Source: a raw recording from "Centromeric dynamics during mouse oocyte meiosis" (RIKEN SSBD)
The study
Confocal time-lapses of mouse oocytes in meiosis, following SUMO, PIAS ligases, Sgo2 and PP2A at centromeres, and centromeric cohesion.

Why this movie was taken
It belongs to a set of oocytes expressing tagged SUMO2 or SUMO3 in a conjugatable (gg) or non-conjugatable (ga) form; the ga form is presumably the control for signal that depends on conjugation. Going by the folder name, this one is SUMO3 ga. It is one of two recordings in the session, probably consecutive parts. Green is the tagged SUMO; magenta is not named for this set and is probably H2B-mCherry (chromosomes), as elsewhere in the study. Each frame is a maximum projection of 10 planes 2.7 µm apart, so depth is lost and structures at different heights overlap. 15 frames, about 9.41 min apart, 0 to 131.7 min; 0.085 µm per pixel, field 30 µm. The meiotic stage at the first frame is not recorded, and no treatment is stated. Jumps of the whole field are probably microscope re-centring. Images are smoothed, gamma 0.8, with one fixed contrast per channel for this movie, so a weak channel may show mostly background; bleaching is uncorrected. Nobody selected this recording for what it shows, and it may be uneventful.

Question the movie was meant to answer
Where is tagged non-conjugatable SUMO3 in the oocyte relative to the magenta signal, and does either distribution change over time?

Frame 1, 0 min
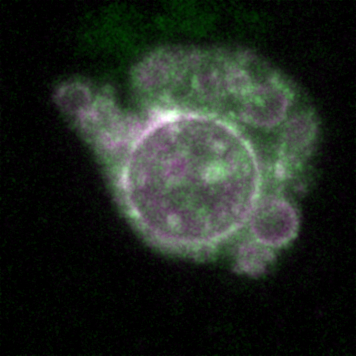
Mouse oocyte meiosis depends on centromeric cohesion, which Sgo2 and PP2A protect from separase at the first division. SUMO normally joins its targets through its C-terminal diglycine, using an E1 enzyme, Ubc9 and ligases such as PIAS proteins. Tagged SUMO3 ga should not be able to form that bond, so this control asks where SUMO3 goes without conjugation, by free diffusion or non-covalent binding.

The oocyte is still in prophase arrest: the bright body is almost certainly its intact nucleus, the germinal vesicle, about 20 µm across (around 25 µm is typical, PMC7054987) and unusually lobed. Its 11 µm sphere is the large atypical nucleolus, ringed by H2B-marked chromatin; smaller nucleoli with chromatin rims sit in the lobes. SUMO3 fills the nucleoplasm, while the cytoplasm is dark at this contrast apart from a faint haze beside the nucleus.

SUMO3 is also concentrated on the chromatin rim and on a thick chromatin cap to one side. Endogenous SUMO likewise enriches along this rim in mature oocytes (PMC9194678), so non-covalent binding to chromatin proteins is plausible, although bleed-through may add to it. Chromocentres gather at the nucleolus at this stage (PMC10380668), so the cap may hold centromeres. Signal over the nucleolus can come from nucleoplasm or chromatin above and below it.

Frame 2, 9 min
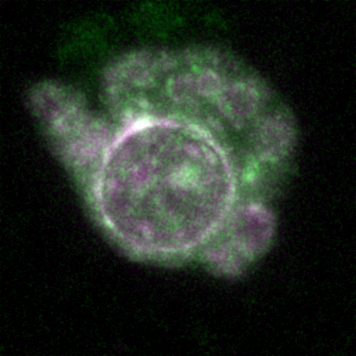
The oocyte stays in prophase over these nine minutes: the nucleus keeps its boundary, SUMO3 stays inside it, and the chromatin neither condenses nor leaves the nucleolus. The nucleolus remains about 11 µm wide with its chromatin rim and cap in place. The nucleus and the cytoplasmic haze beside it shift together by about 2.4 µm, which suggests stage re-centring or shared drift rather than nuclear migration.

The main SUMO3 patch over the nucleolus keeps its place, about 2 µm off-centre, and the H2B signal is raised there too. Free SUMO3 would be expected to even out across this distance within seconds to minutes, so a lasting patch suggests non-covalent binding or trapping, probably on chromatin lying over or under the nucleolus in the projection. SUMO3 also persists at the chromatin cap.

The small nucleoli change most: those in the broad lobe look rearranged, and the chromatin rims of the nucleolus at the narrow lobe's tip and of the one on the opposite side blur. Slight shifts between the widely spaced planes would blur a thin rim, so loss of chromatin from these nucleoli cannot be concluded.

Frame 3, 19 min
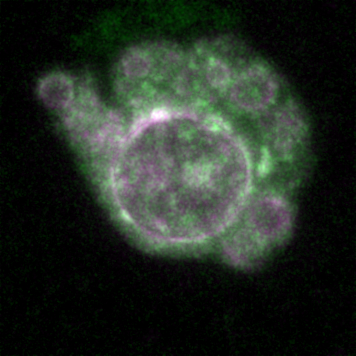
The nucleus keeps its envelope and its nucleoli for another nine minutes, so meiosis has not resumed. The small nucleolus at the narrow lobe's tip, blurred at 9 min, again shows a closed chromatin rim, which favours small movements between the widely spaced planes over any real loss. Nucleoli in the broad lobe also look rearranged, with rounded profiles now clearer near its outer edge, but movement cannot be separated from a change in depth.

The main nucleolus stays close to 11 µm wide inside its chromatin rim. The SUMO3 patch over it holds its approximate place but stands out less from the H2B signal, a small difference that need not mean release. In the nucleoplasm, a SUMO3-rich focus that also carries H2B persists beside the same part of the rim and looks more elongated. Because this SUMO3 should not conjugate, non-covalent binding, trapping or aggregation probably keeps it there. H2B still reveals no condensed chromosomes, and the shared shift with the neighbouring haze continues.

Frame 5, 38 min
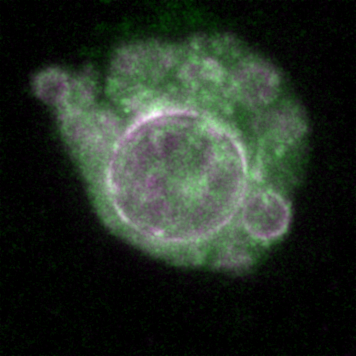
The nucleus stays intact while its contents rearrange, so the oocyte remains in prophase. Sister oocytes filmed on the same schedule lose their nuclear SUMO and begin condensing chromosomes at about 28 to 47 min; this one shows neither by 38 min. The main nucleolus stays close to 11 µm wide. The chromatin cap on its rim spreads by 28 min into a longer arc rich in both H2B and SUMO3, and stays that way at 38 min. The cap may be flattening along the nucleolar surface, or the nucleolus may have turned slightly.

The SUMO3-rich focus in the nucleoplasm is compact at 28 min and almost gone at 38 min, while the nucleoplasm around it keeps its signal, so general bleaching does not explain the loss. It may have dispersed or slipped between planes, which weakens my earlier suggestion of stable trapping. The SUMO3 patch over the nucleolus stays within about 2 µm of its centre but looks more diffuse at 38 min, a single-frame change that could also be depth.

The small nucleolus beside the main one now shows a complete chromatin rim. H2B still shows no condensed chromosomes.

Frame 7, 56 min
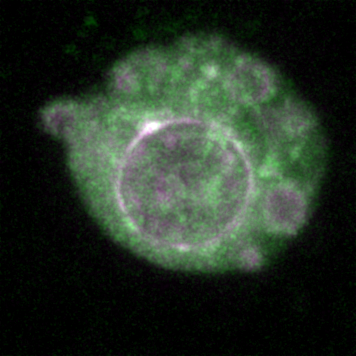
The nucleus is filling out and beginning to round up while its envelope stays closed. Its projected area is now about 12–17% larger than at the start. At 47 min a cleft still separates the narrow lobe from the broad one; by 56 min SUMO3-filled nucleoplasm occupies it and the lobe is shorter and broader, its tip drawn in by about 1 µm. Swelling as protein is imported, or easing of cytoskeletal forces that held the lobe out, could explain this, though a tilting nucleus would look similar in projection.

Nucleoplasmic SUMO3 has risen by nearly 30% since the first frame, against under 10% for H2B. Synthesis of the tagged protein followed by nuclear import is the likeliest cause, since bleaching would lower it.

The main nucleolus remains close to 11 µm wide, but the arc of chromatin on its rim has gathered again into a compact cap rich in both H2B and SUMO3. That weakens my earlier idea of flattening; a stable chromocentre cluster turned in and out of profile is now likelier. The small nucleolus beside it has moved slightly away, and its blurrier rim may be a depth change. H2B still reveals no condensed chromosomes.

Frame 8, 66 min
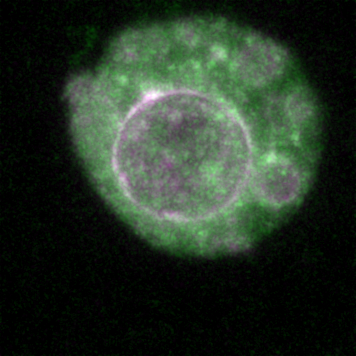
The nucleus keeps rounding up as its narrow lobe draws in. Measured against the main nucleolus, the lobe's tip has retracted by about 2 µm, leaving a low shoulder. The small bump on the opposite margin is smoother too, while the nucleoplasm beneath the nucleolus has thickened. Swelling against the envelope, or weaker pull from the cytoskeleton, would let envelope tension draw the lobe back. The nucleus has also moved about 2.5 µm without a clear matching shift of the cytoplasmic haze beside it, so it is probably moving or tilting within the oocyte, and stage drift alone no longer explains its displacement.

The main nucleolus stays about 11 µm wide. Its chromatin cap is a little dimmer in SUMO3, while another stretch of rim is broader, consistent with perinucleolar chromatin turning or changing depth. The small nucleolus lies close to the main one again with a clear rim, so its earlier separation was transient. The rim of the nucleolus at the lobe's tip is no longer distinct, but its loss cannot be concluded.

SUMO3 still forms an off-centre patch over the nucleolus, and H2B shows no condensed chromosomes.

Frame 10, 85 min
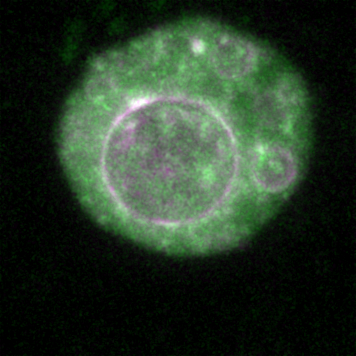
The nucleus is now nearly round, its envelope still intact and SUMO3 still held inside. The remaining shoulder shrinks at 75 min and merges into a continuous margin by 85 min, while the nucleoplasm on that flank thickens by roughly 1 µm. Swelling or relaxed cytoskeletal restraint could do this, though tilting could contribute. Nucleoplasmic SUMO3 is about 50% above its starting level, against about 16% for H2B, as continued synthesis and import would give.

A compact chromatin focus brightens sharply beside a small nucleolus in the broad lobe at 75 min, more than twice the average nuclear H2B, and carries SUMO3 as well. A dimmer spot lay there before, so it has either compacted or come into focus. It is probably a chromocentre, or chromatin around a very small nucleolus, and may carry centromeres.

The main nucleolus stays near 11 µm wide and keeps its chromatin cap in both signals. The small nucleolus beside it, about 4 µm wide, keeps its size but sits about 1 µm away in both new frames. A small bright body now lies within its outline, inside it or overlapping. The SUMO3 patch over the main nucleolus blurs, then becomes compact again. H2B still shows no condensed chromosomes.

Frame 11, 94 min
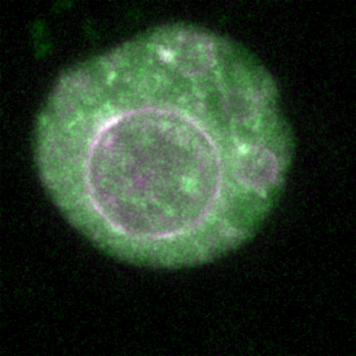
The nucleus turns as a unit over this interval, by roughly 10° within the image plane. The chromatin cap, a bright stretch of the opposite rim, the small nucleoli and the bright chromatin focus all shift around the main nucleolus in the same sense. The SUMO3 patch over the nucleolus turns less clearly. Such coherence points to rotation of the whole nucleus, with nucleoli and chromatin mechanically coupled, rather than independent movement of each nucleolus. The cytoplasmic haze moves differently and ends about 1.5 µm farther from the nucleus, so stage drift alone cannot explain this. Actin-positive vesicles keep the prophase nucleus moving in other mouse oocytes (PMC7054987), and could drive it here.

The flank facing the haze now looks flattened, with a low shoulder, so the lobe may not be fully absorbed; tilting may have hidden part of it.

The main nucleolus remains about 11 µm wide inside its chromatin rim. The small nucleolus keeps its roughly 1 µm gap, although its rim is fainter, possibly through depth. The SUMO3 patch stays compact, consistent with binding or trapping, and H2B shows no condensed chromosomes.

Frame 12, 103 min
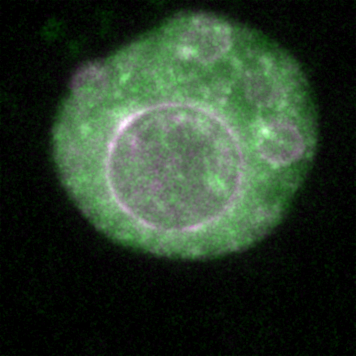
The nucleus loses some of its smooth outline as small nucleoli come up against its envelope. A rounded bump about 2.5 µm wide stands out on the shoulder left by the narrow lobe. It has less SUMO3 relative to H2B than the adjoining nucleoplasm, as expected of a small, chromatin-rimmed nucleolus pressed against the envelope, perhaps the one lost from the lobe's tip at 66 min. Turning may have brought it back into profile, which weakens my account of steady lobe retraction.

The chromatin cap, the bright stretch of opposite rim and the small nucleoli turn another 5–9° around the main nucleolus, while the haze shifts less than the nucleus, again favouring rotation of the nucleus within the oocyte. The SUMO3 patch over the nucleolus does not follow that turn; it lies slightly nearer the rim and looks elongated, so it may be only loosely attached or at another depth.

The main nucleolus stays near 11 µm wide and H2B shows no condensed chromosomes, so the oocyte is still in prophase.

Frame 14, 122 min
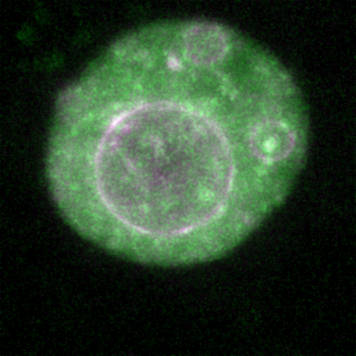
The nucleus rocks rather than rotating steadily: by 113 min the chromatin cap, the opposite bright rim and the small nucleoli have turned back together by about 7–8° around the main nucleolus, and by 122 min they swing forward again by 5–7°. This reversal corrects any impression of continued one-way rotation and fits a nucleus jostled by its cytoplasm. The marginal bump sinks to a low shoulder and the flank beside it rounds out, so the small nucleolus there has probably slipped inward or out of profile.

The small nucleolus near the broad lobe's margin becomes rounder with a clearer chromatin rim, while the chromatin focus beside it moves roughly 1 µm away; that focus keeps its H2B but stands out less in SUMO3. The focus on the other small nucleolus, rich in SUMO3 and H2B, now lies within its outline, probably by rolling over or under it; entry cannot be shown.

The main nucleolus stays near 11 µm wide. The SUMO3 patch over it fades at 113 min and remains weaker than before, suggesting dispersal or a depth change. Faint strands appear over the nucleolus in both signals, probably perinucleolar chromatin seen face-on, but no condensed chromosomes.

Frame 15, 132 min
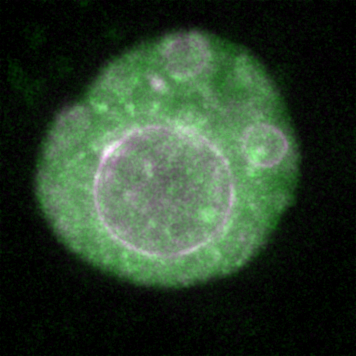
The nucleus turns again as a unit: the chromatin cap, the small nucleoli and the bright chromatin focus swing 6–10° around the main nucleolus in the same sense. The shoulder toward the haze rises into a broad lobe behind a fresh notch. Turning probably brings the lobe back into profile, though renewed bulging of the envelope cannot be excluded; either way, the earlier retraction was not complete.

The SUMO3 patch over the nucleolus is compact again, so its fading at 113–122 min was probably depth rather than dispersal. The focus on the neighbouring small nucleolus shifts toward its edge, favouring overlap over entry. Small SUMO3 foci stand out in the nucleoplasm above the main nucleolus.

The main nucleolus stays near 11 µm wide, and its chromatin strands shorten to patches without condensed chromosomes. The oocyte therefore ends the recording with its germinal vesicle intact. SUMO3 ga has stayed nuclear throughout, and its nucleoplasmic level is now about 60% above the start. Its contrast on dense chromatin has fallen: the rim and cap still carry H2B strongly but now stand out much less in SUMO3, as expected if a growing free pool surrounds a limited bound one.

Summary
The oocyte stays in prophase arrest for the whole 132 min. The bright body is its germinal vesicle, with an 11 µm nucleolus ringed by H2B-marked chromatin, several smaller chromatin-rimmed nucleoli, and SUMO3 ga throughout the nucleoplasm. At 0–38 min the nucleus is lobed. Its projected area grows by about 15% in the first 47 min and it rounds up between 56 and 85 min, though a bump at 103 min and a lobe at 132 min mean that tilting accounts for some of this. The chromatin cap on the nucleolus turns about 30° in all, mostly between 66 and 103 min, with rocking at 113–122 min. The envelope does not break down and no chromosomes condense. I am confident of this identification: sister oocytes of the session begin with the same nuclear organisation, then break down and form bivalents.

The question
Largely answered. SUMO3 ga is nuclear, with the cytoplasm dark at this contrast. It is diffuse in the nucleoplasm and also enriched with H2B on the perinucleolar rim, the chromatin cap and a few foci. Over time nucleoplasmic SUMO3 rises by about 60%, against about 17% for H2B, while SUMO3's excess on the rim falls by about 40% as the H2B excess grows by about 30%. Bleed-through from H2B alone cannot give that opposite change. Frames at 0, 66, 103 and 132 min show it best. Centromeres are not labelled, so only chromatin association can be judged. The two conjugatable sisters I compared have somewhat stronger SUMO on dense chromatin (about 2.0–2.6 times moderate-density areas, against 1.5–1.9 for two ga nuclei at the start), but one nucleus per construct and separate contrast settings prevent a firm comparison.

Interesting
1. SUMO3 ga loses contrast on chromatin as the free pool grows: dense chromatin carries about 1.9 times the SUMO3 of moderate-density areas at 0 min and 1.3 times at 132 min. A limited set of non-covalent binding sites surrounded by newly imported protein would do this; endogenous SUMO also enriches on this rim (PMC9194678). Moderate confidence, since projection and bleaching contribute. FRAP, a SIM-binding mutant and single-plane imaging would test it.

2. This nucleus persists while three sisters on the same schedule lose nuclear SUMO by 28–47 min. It is smaller (about 20–21 µm against 25–27 µm), initially lobed, with several nucleoli, and could be meiotically incompetent or stressed. Confidence in the delay is high, in the cause low. Following it longer, with a lamin label and oocyte size, would help.

3. A compact H2B and SUMO3 focus beside a small nucleolus brightens at 75 min and turns with the nucleus. It may be a chromocentre; chromocentres and centromeric DNA gather at the nucleolus at this stage (PMC10380668). Low to moderate confidence. A major-satellite or CENP label would identify it.

